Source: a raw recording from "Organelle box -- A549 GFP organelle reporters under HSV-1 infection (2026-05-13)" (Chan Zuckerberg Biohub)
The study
Live A549 human lung adenocarcinoma cells, each well carrying one GFP-tagged organelle marker, are left uninfected or infected with mCherry-tagged herpes simplex virus 1 (HSV-1) at MOI 3 and imaged by spinning-disk confocal.

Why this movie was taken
It is one of 15 infected fields (well B5) filmed with the ribosome marker; 8 uninfected fields come from well A5. Nobody chose it for what it shows, so it may be uneventful. Top left: GFP-tagged RPL36 (ribosomes), a maximum projection that may not span the cells' whole depth. Top right: label-free phase reconstructed from brightfield, one plane. Bottom left: viral mCherry, which fills infected cells, one plane. Bottom right: Hoechst (DNA), one plane. There are only 8 frames, every 3 h from 0 to 21 h after virus was added, so cells can move, divide or detach unseen between frames. Scale 0.352 µm per pixel. Fluorescence is reduced in size and shown at fixed contrast with gamma 0.7; the brightest parts can saturate. Bleaching, drift and focus are not corrected. Fields of one well may overlap and are not independent replicates.

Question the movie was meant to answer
Do the ribosome marker, viral mCherry, DNA stain and cell shape change over 21 h after virus is added, and if so when and in which cells?

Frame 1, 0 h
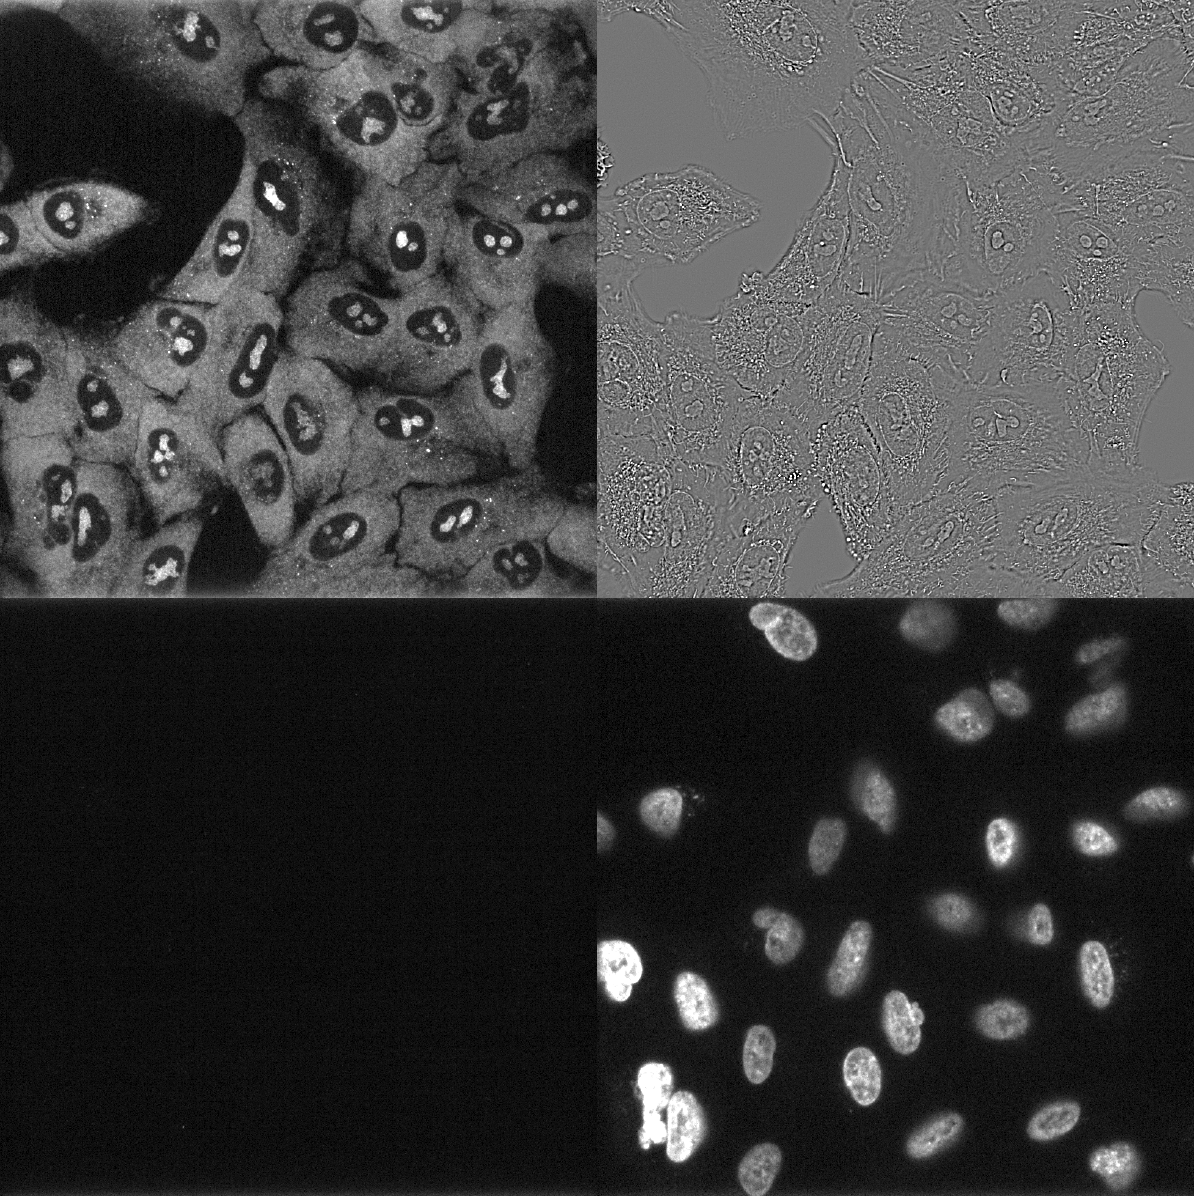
These A549 lung carcinoma cells are making ribosomes normally, and HSV-1, just added, has not yet visibly expressed its genes. RPL36 is a protein of the large (60S) ribosomal subunit. It is made in the cytoplasm, imported into the nucleus, assembled with ribosomal RNA in the nucleolus, then exported to the cytoplasm to translate mRNA. The GFP tag maps that route: one to several bright, often lobed nucleoli sit in a dark nucleoplasm, surrounded by a cytoplasm filled with an even haze of ribosomes. The sparse bright cytoplasmic specks are of unknown nature, perhaps lysosomes or tag aggregates.

The virus brings no ribosomes of its own. In other work, HSV-1 delivers its DNA through nuclear pores, builds replication compartments that push host chromatin aside, alters nucleoli and takes over translation. The experiment asks whether and when these cells show such changes as viral mCherry rises.

At present no cell has mCherry above background, as expected before viral proteins accumulate. The cells are flat and spread in a nearly continuous sheet with a few gaps. Most nuclei are smooth ovals with textured chromatin, but a few are lobed, fragmented or very bright with Hoechst. Those irregularities precede any viral effect, so they should not later be credited to infection.

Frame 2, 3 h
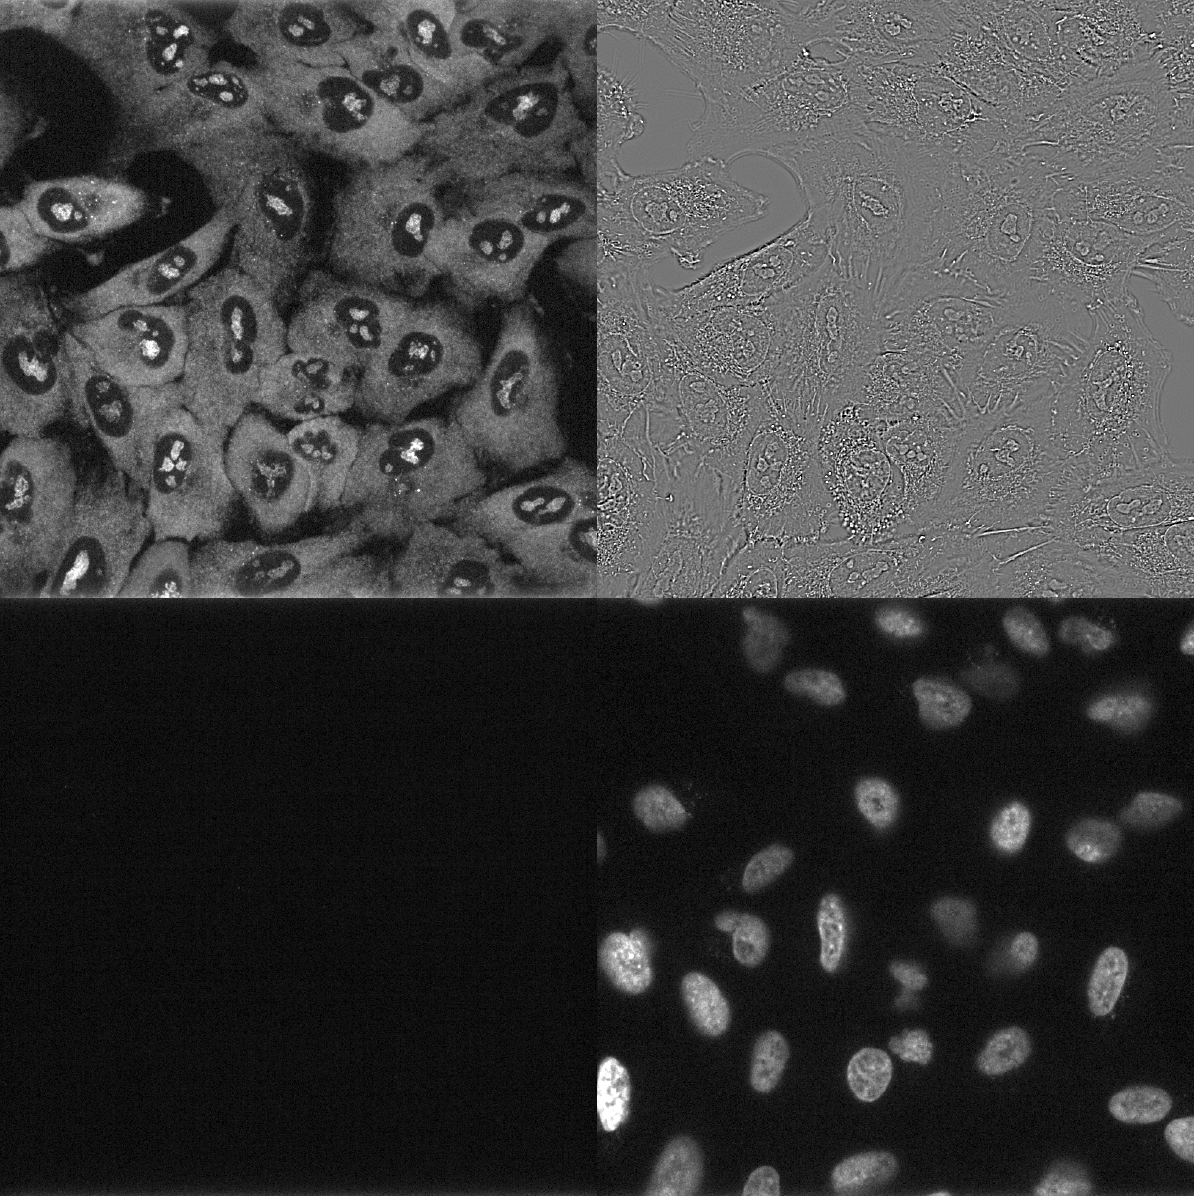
The cells are still growing and making ribosomes, with no visible sign that the virus has taken over. Viral mCherry remains at background everywhere. At 3 h this does not show that the cells are uninfected: in other work HSV-1 is already expressing its immediate-early genes by then, and mCherry also needs time to accumulate and mature.

RPL36 still fills compact, lobed nucleoli and the cytoplasm, so the 60S assembly route looks intact. One cell near the centre, whose nucleus carried a small bleb at 0 h, has probably divided unseen: two small adjoining cells with lobed nuclei now lie in its place. Both already have RPL36-rich nucleoli, which would mean nucleoli have re-formed since mitosis. Beside them, a cell's nucleus has rounded up, with more strand-like chromatin and a branched, fainter nucleolus. That nucleolus was already diffuse at 0 h, so early prophase is as plausible as infection.

Cells also crawl, and some spread along or into the gap, as healthy A549 cells do.

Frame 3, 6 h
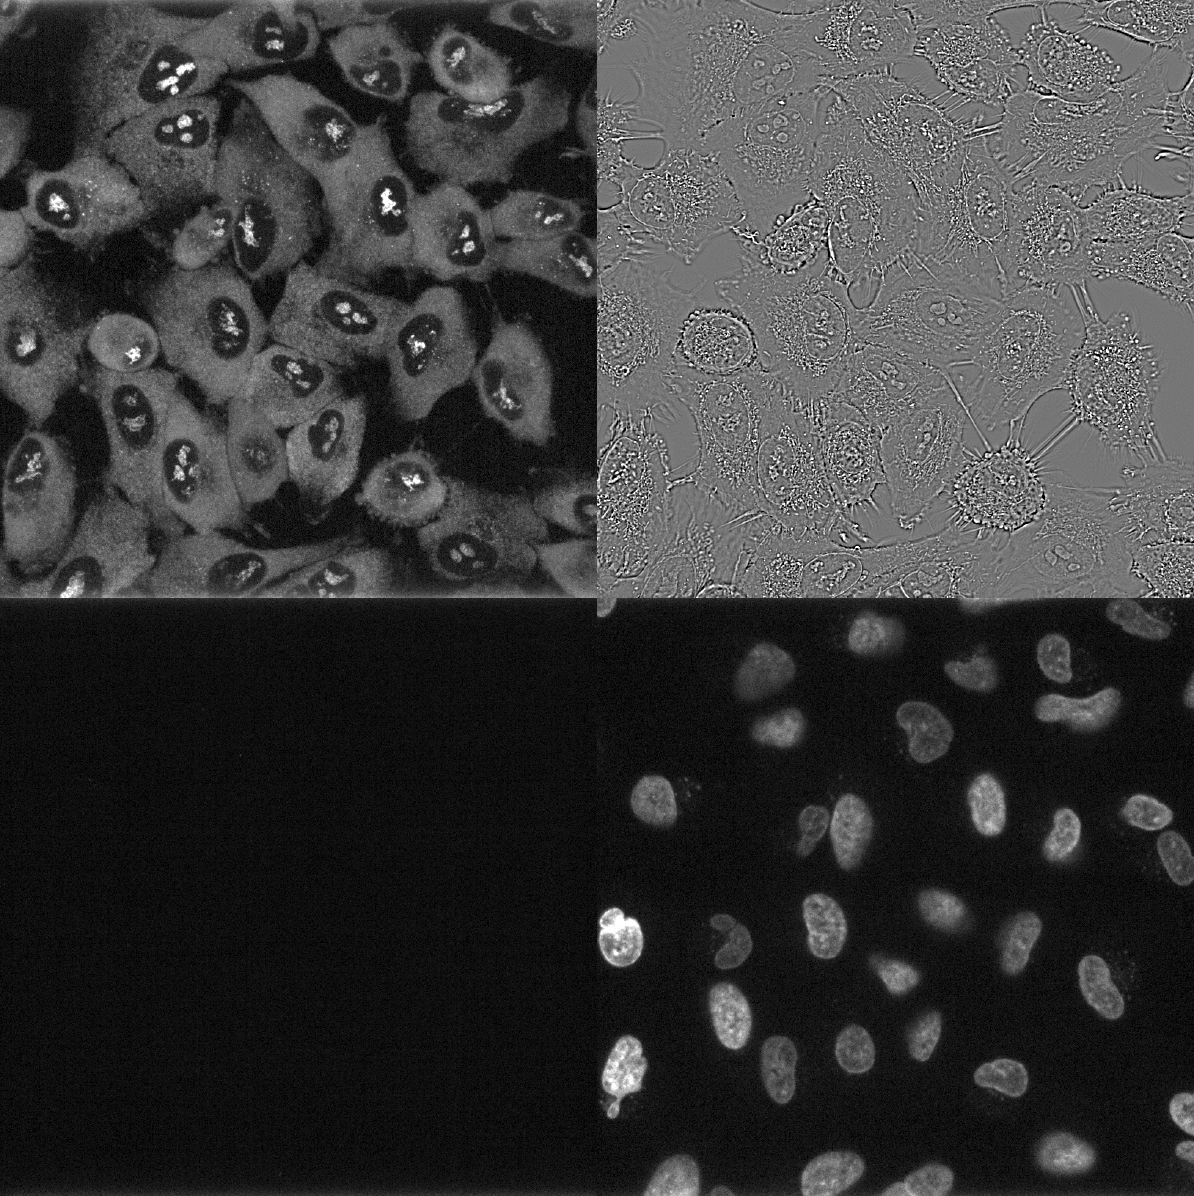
The cells have begun to lose their spread shape, the first widespread change that fits HSV-1 infection, although viral mCherry is still at background everywhere. The sheet has shrunk from about 85% to 74% of the field since 3 h, opening gaps between neighbours, and several cells have rounded. One in the lower right, flat with an oval nucleus at 3 h, is tethered by thin retraction fibres, so its body has pulled in while old adhesions hold. This is not mitotic rounding, because its nucleus and nucleoli persist. Uninfected cells imaged on the same schedule in another well stay flat and keep spreading, so stress from imaging alone is an unlikely cause.

Fusion may also have begun. Two upper cells that were separated by a cleft at 3 h now share one RPL36-filled cytoplasm with no visible border between their nuclei.

A few nuclei are indented or kidney-shaped, some with a sharper Hoechst rim. RPL36 marks smaller, more jagged nucleoli, whose bright area per nucleus has fallen from about 26 to 19 µm² without becoming brighter, perhaps from altered 60S assembly.

The possible prophase cell still has one round nucleus and a single faint nucleolus, so the prophase reading is weakened.

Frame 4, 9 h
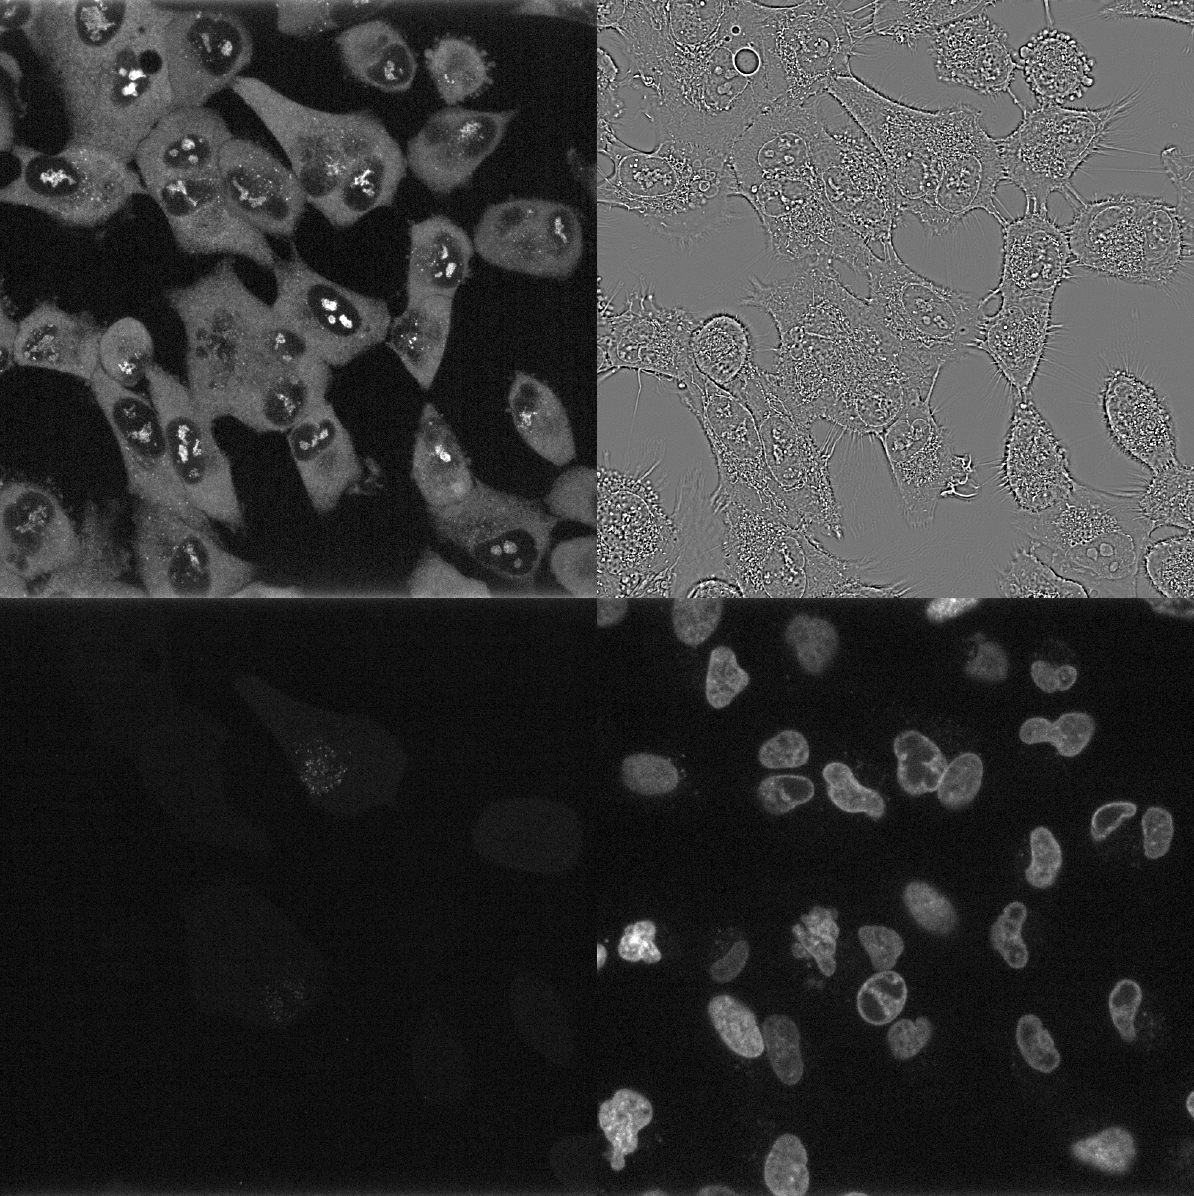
HSV-1 is now expressing visible viral protein and remodelling nuclei, so infection is clear in some cells. mCherry has risen faintly in a minority. At least six nuclei in these cells show Hoechst pushed to the rim and into strands around DNA-poor cavities, which fits viral replication compartments displacing host chromatin. In only two of them has mCherry formed puncta over the nucleus, probably where tagged viral protein concentrates, perhaps assembling capsids. A small cell between the centre and the right edge already has a cavitated nucleus but almost no mCherry, so nuclear remodelling can precede the visible reporter.

Several mCherry-positive cells hold two or more nuclei in one continuous RPL36-filled cytoplasm, including a pair at the right that was separate at 6 h. Infected cells have probably fused, as HSV-1 glycoproteins can drive. In the upper wedge-shaped syncytium, the remodelled nucleus has a faint, scattered nucleolus while its neighbour keeps a bright one, so nucleolar change seems to be local to each nucleus.

Gaps have widened, leaving little more than half the field covered, and one cell at the upper right is blebbing. The supposed prophase cell probably owns one of the cavitated nuclei, which would favour infection.

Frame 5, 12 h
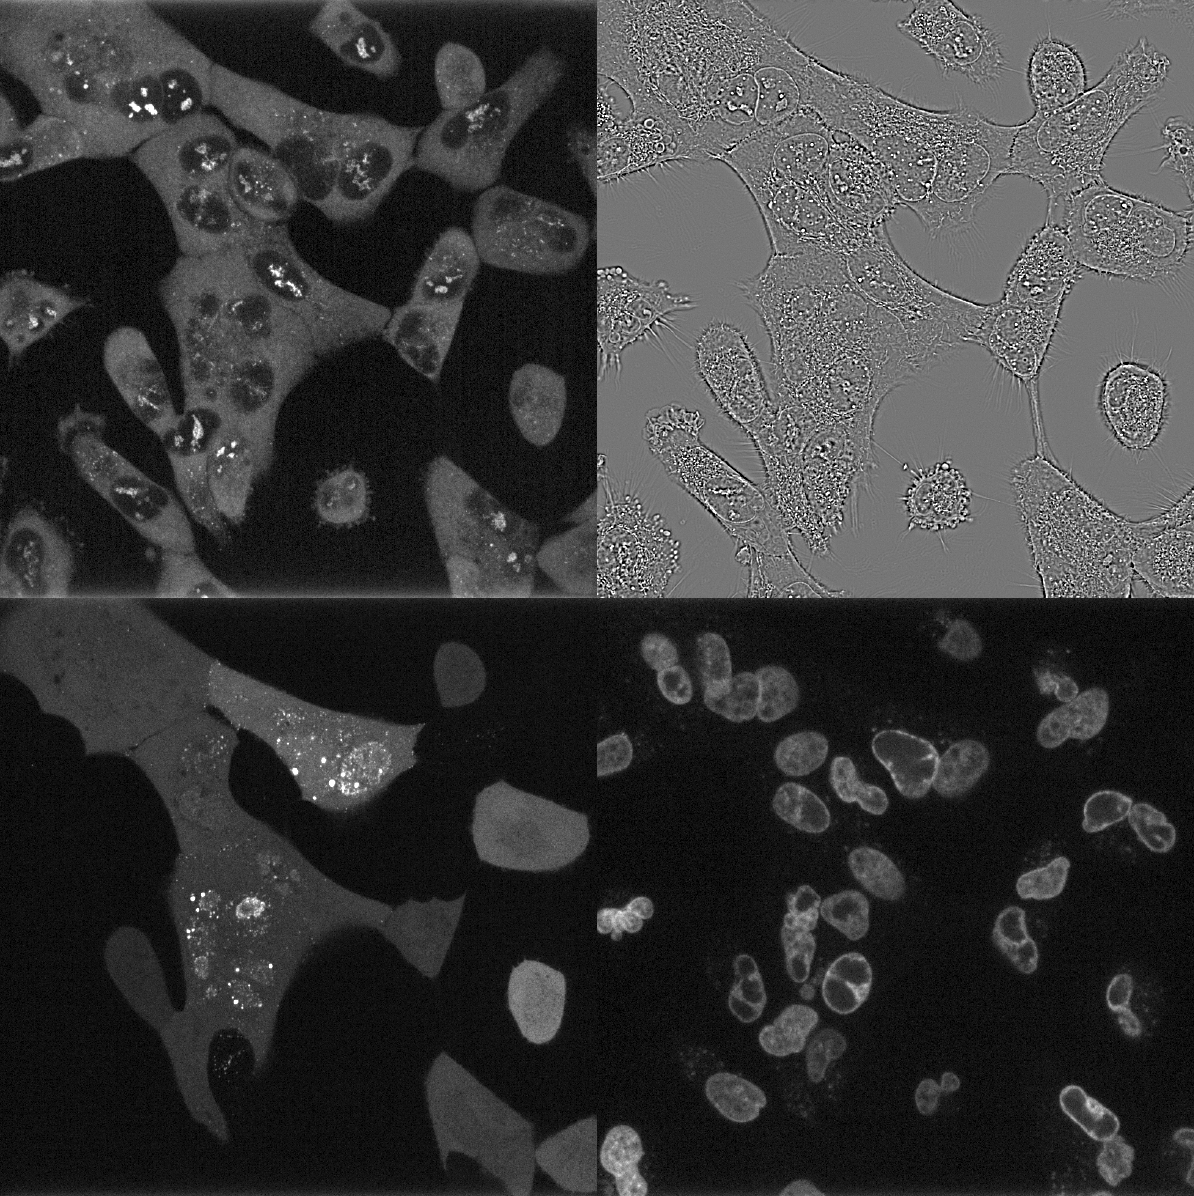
HSV-1 protein production has risen sharply: viral mCherry now fills about half of the cells, which hold roughly three-quarters of the cell area because many are syncytia. The neighbour of the central syncytium that was mCherry-negative at 9 h now matches it in mCherry. A thin RPL36-dark seam still runs between them, so it has not clearly joined that syncytium. It more probably fused with the two-nucleus cell above, from which no seam divides it, though its own expression could also have caught up. Sharp mCherry steps elsewhere mark membranes that still separate cells, including negative cells enclosed by positive ones.

Replication compartments have probably enlarged. In the upper wedge, the nucleus with puncta at 9 h is now swollen and nearly empty of Hoechst except at its rim, and has lost RPL36-bright nucleoli. Its neighbour, now studded with mCherry puncta, keeps its chromatin and a branched nucleolus, so nuclei sharing one cytoplasm are at different stages. Large cytoplasmic mCherry spots are new, perhaps viral assembly sites or aggregates.

RPL36 remains cytoplasmic, so ribosomes seem to persist as nucleoli fade. Some mCherry-negative cells also round or bleb, so early infection or stress remains possible there.

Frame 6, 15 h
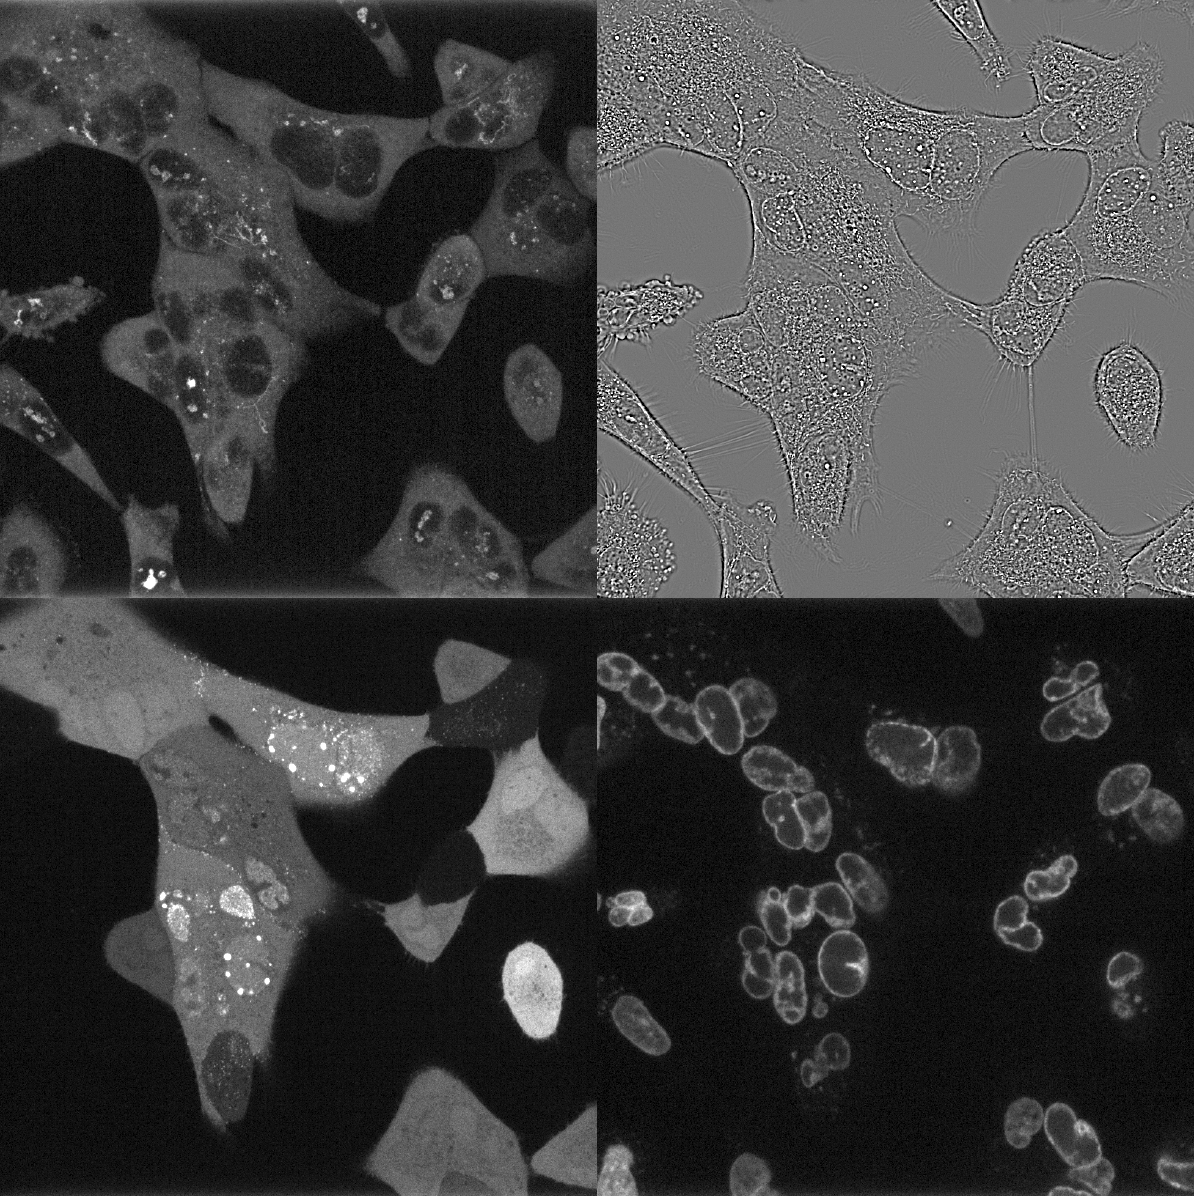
HSV-1 is now deep into late infection: mCherry has risen in most expressing cells, and loss of nucleoli has become common. In the upper-left syncytium, nuclei that held brilliant RPL36 nucleoli at 12 h are now dark, with Hoechst thinned to a rim. The lagging nucleus of the upper wedge has likewise lost its branched nucleolus. RPL36 persists in the cytoplasm, where bright specks and short strands of unknown nature have appeared near nuclei. mCherry-negative cells below and at the left edge keep compact nucleoli, which ties the loss to infection, though a positive cell at the lower right also retains some.

Fusion continues. The mCherry-negative cell enclosed above the centre at 12 h has lost its outline, and about four nuclei now share the upper central cytoplasm. mCherry has risen less there than in the syncytium below, leaving a sharp step between them; dilution by the absorbed cell could explain it.

Two nuclei below that step are now filled with mCherry, probably as viral protein accumulates where compartments have expanded. mCherry dots line some cell borders, perhaps virus delivered to contacts.

Several infected cells have re-spread, so rounding is not a one-way path to detachment.

